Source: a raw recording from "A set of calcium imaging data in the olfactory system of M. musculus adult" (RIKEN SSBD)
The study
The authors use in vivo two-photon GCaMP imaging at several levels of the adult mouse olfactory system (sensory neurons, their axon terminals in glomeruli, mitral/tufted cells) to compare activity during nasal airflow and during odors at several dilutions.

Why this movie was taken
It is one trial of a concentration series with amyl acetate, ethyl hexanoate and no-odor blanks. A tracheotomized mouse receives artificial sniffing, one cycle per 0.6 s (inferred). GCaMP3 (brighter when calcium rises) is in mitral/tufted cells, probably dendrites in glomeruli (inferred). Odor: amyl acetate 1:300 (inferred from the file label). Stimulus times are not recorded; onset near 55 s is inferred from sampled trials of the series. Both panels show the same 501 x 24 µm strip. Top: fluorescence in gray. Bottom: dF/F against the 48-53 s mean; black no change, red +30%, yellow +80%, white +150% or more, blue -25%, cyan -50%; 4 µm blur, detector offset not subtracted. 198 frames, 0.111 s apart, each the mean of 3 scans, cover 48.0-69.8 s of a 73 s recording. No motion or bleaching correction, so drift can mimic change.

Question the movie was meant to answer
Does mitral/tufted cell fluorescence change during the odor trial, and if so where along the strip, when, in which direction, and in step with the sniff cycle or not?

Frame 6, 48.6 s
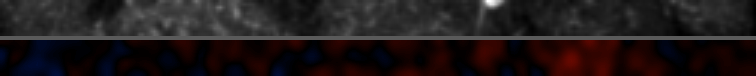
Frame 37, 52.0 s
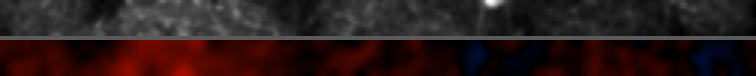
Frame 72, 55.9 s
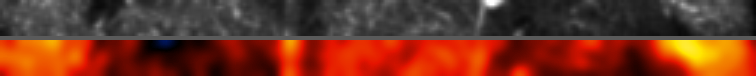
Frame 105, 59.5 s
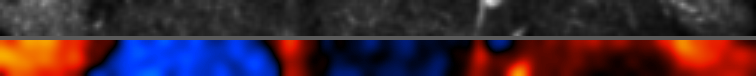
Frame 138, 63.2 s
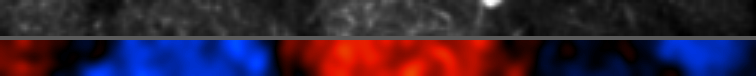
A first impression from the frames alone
The glomerulus loses its airflow pulse before it loses mean calcium. Seen: at odor onset the swing of about 10% either way flattens while the mean rises slightly (55.4-56.1 s). The drop to about 20% below baseline comes only later, between about 56.3 and 58 s, starting in separate spots. A single rapid inhibition should lower pulse and mean together. Established: airflow sensitivity of sensory neurons depends on the same cAMP cascade as odor transduction. Inference: odor may first occlude the mechanical response, filling the troughs, with adaptation or slower inhibition then lowering the mean. Odor input at another sniff phase cancelling the modulation is an alternative.

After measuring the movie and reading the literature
Odor disrupts sniff rhythm before calcium falls
In one spot of one mouse's smell center, amyl acetate weakened or re-timed the calcium pulse of each artificial sniff from the first sniff or two, while average calcium fell about two seconds later; another odor lowered both within about one sniff of each other.

The cause of this effect is untested: no sensory-terminal movie of this glomerulus, airflow manipulation or repeat trial was available here. What can be judged is the order of events in one glomerulus of one mouse, one trial per condition.

Without odor, mitral/tufted calcium swings 18% either way at every 0.60 s sniff. When amyl acetate 1:300 arrives near 55 s, peak-to-peak swing drops from 0.36 to 0.19 in the first cycle (baseline minimum 0.335); the mean settles 31% low only by about 58 s. Haze from excited neighbors inflates the early mean. In the patch's own fine texture the small rise disappears: the mean is 4-16% down for three cycles, then halves. The 'separate spots' mirror where the early rise was smallest and baseline brightness.

By first half-crossing, mean lags pulse by 2.0-2.8 s in 3 of 3 acetate movies, against 0.1-0.5 s when pulse and mean are simulated to scale together. Two results narrow this. Hexanoate is not strictly simultaneous: it lags 0.6-0.8 s. And counting the last time the in-focus pulse exceeds half, the lag is 2.0 s at 1:100, 0.9 s at 1:300, and only 0.6 s at 1:2700, where the pulse rebounds at a new phase. So 'loses its pulse' fits 1:100 best; 'pulse re-timed' fits all three.

Re-timing is the steadier result: the residual peak advances 0.20-0.26 s (or is delayed 0.34-0.40 s) in 3 of 3 acetate trials, raw and in focus, versus 0.02-0.03 s with hexanoate. It is not private to this patch: the middle and far-right patches advance 0.16-0.19 s with acetate, while the right patch does not, so a change in the sniff device is unlikely. The blank keeps a full pulse while its mean rises 12%.

A single prompt inhibition fits poorly, supporting the reader's starting point. The reader's preferred occlusion is not supported, since trough-filling alone predicts no phase shift; odor input at another phase is nearer. Pure addition to an intact pulse would raise the mean too much at 1:300 and 1:100, though nearly right at 1:2700. I favor re-timed, less rhythmic input, then suppression or adaptation, in the nose or the bulb.

The ingredients are known. The nearest opened paper, PMC8059884, reports odor-specific loss of inhalation coupling and biphasic drive; PMC3260228 reports re-timed firing at constant rate. The probable source, Iwata et al. 2017, was not opened. What remains is a modest new case: this order, with a second odor in the same glomerulus lacking the long lag and the phase shift.

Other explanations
1. Occlusion of airflow sensing in sensory neurons, then adaptation (the reader's inference), about 15%. For: steadier drive with a roughly held mean. Against: simple trough-filling predicts no re-timing. Needed test, terminal imaging, not run.
2. Simple addition of antiphase odor excitation to an intact airflow pulse, about 12%. For: required component lags about half a cycle in 3 of 3 acetate trials; 1:2700, with a strong shifted pulse and a raised mean, is near (0.33-0.46 rise needed, 0.25 measured). Against: 1:300 and 1:100 need at least about 0.24-0.36, measured 0.03-0.08 (decay 0.2-0.3 s). Concurrent inhibition could rescue it.
3. Prompt inhibition hidden by light from neighbors or other depths, about 12%. For: haze makes the early rise at 1:300; neighbors share the acetate phase shift; the 1:2700 fit with neighbors has R2 0.92. Against: that fit needs coefficients of 1.6-2.6; 1:300 and 1:100 fit poorly (R2 0.10, -0.45); the middle patch is as bright with hexanoate (+45 counts) while this patch falls; in-focus mean still falls late. An out-of-plane glomerulus is not excluded.
4. Drift, saturation, averaging or excerpting: under 2%. The 1.2 s fits smear absolute times, but both measures share windows.

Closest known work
PMC8059884 (opened; Moran et al. 2021), the nearest. Same: glutamate onto mitral/tufted dendrites can be tonic for one odor and sniff-coupled for another in the same glomerulus; inhalation coherence falls with concentration for the tested esters; biphasic responses in 3.5% of pairs. Differs: glutamate sensor; the passages read do not describe disruption of a no-odor airflow pulse before a fall in mean calcium.
PMC3260228 (opened; Gschwend et al. 2012). Same: firing is redistributed in the breathing cycle at constant rate. Differs: single-cell spikes; no later suppression in the passages read.
PMC8578712 (opened): suppression of mitral/tufted calcium survives GABA-B block and is lost with glutamate-receptor block; bears on the late stage.
PMC7378796 (opened), PMC13116878 (opened): sniff-locked activity without odor, citing mechanosensation and Iwata 2017.
PMC7335155 (opened): antagonism between odors, not odor against airflow.
PMC3432043 (opened): odor changes slow respiratory membrane oscillations in rat.
Left as new: the order, in one glomerulus, with a second odor lacking the 2 s lag and the re-timing.

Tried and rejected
Drift, saturation, repeated frames and averaging: rejected. Proportional scaling with indicator lag: simulated lag 0.1-0.5 s, too short for first crossing at all acetate dilutions and for the strict in-focus lag at 1:100 and 1:300; 1:2700 (0.6 s) is only just above it. My first lag test, amplitude below 50% against mean below -0.10, used unequal criteria and made hexanoate look simultaneous; replaced by a check. Blocks cancelling at different phases: at 1:300 block amplitude is at most 0.080 against 0.158-0.209, phases clustered at 0.14-0.24 s; desynchronized cells within a block remain possible. Separate inhibitory foci: not supported. Other patches: a loose form of the order also appears in 1 other odor pair, the left patch with hexanoate. Dose: early rise is largest at the weakest acetate (+0.33 at 1:2700, +0.11 at 1:300, +0.03 at 1:100), but dilution is confounded with trial order.

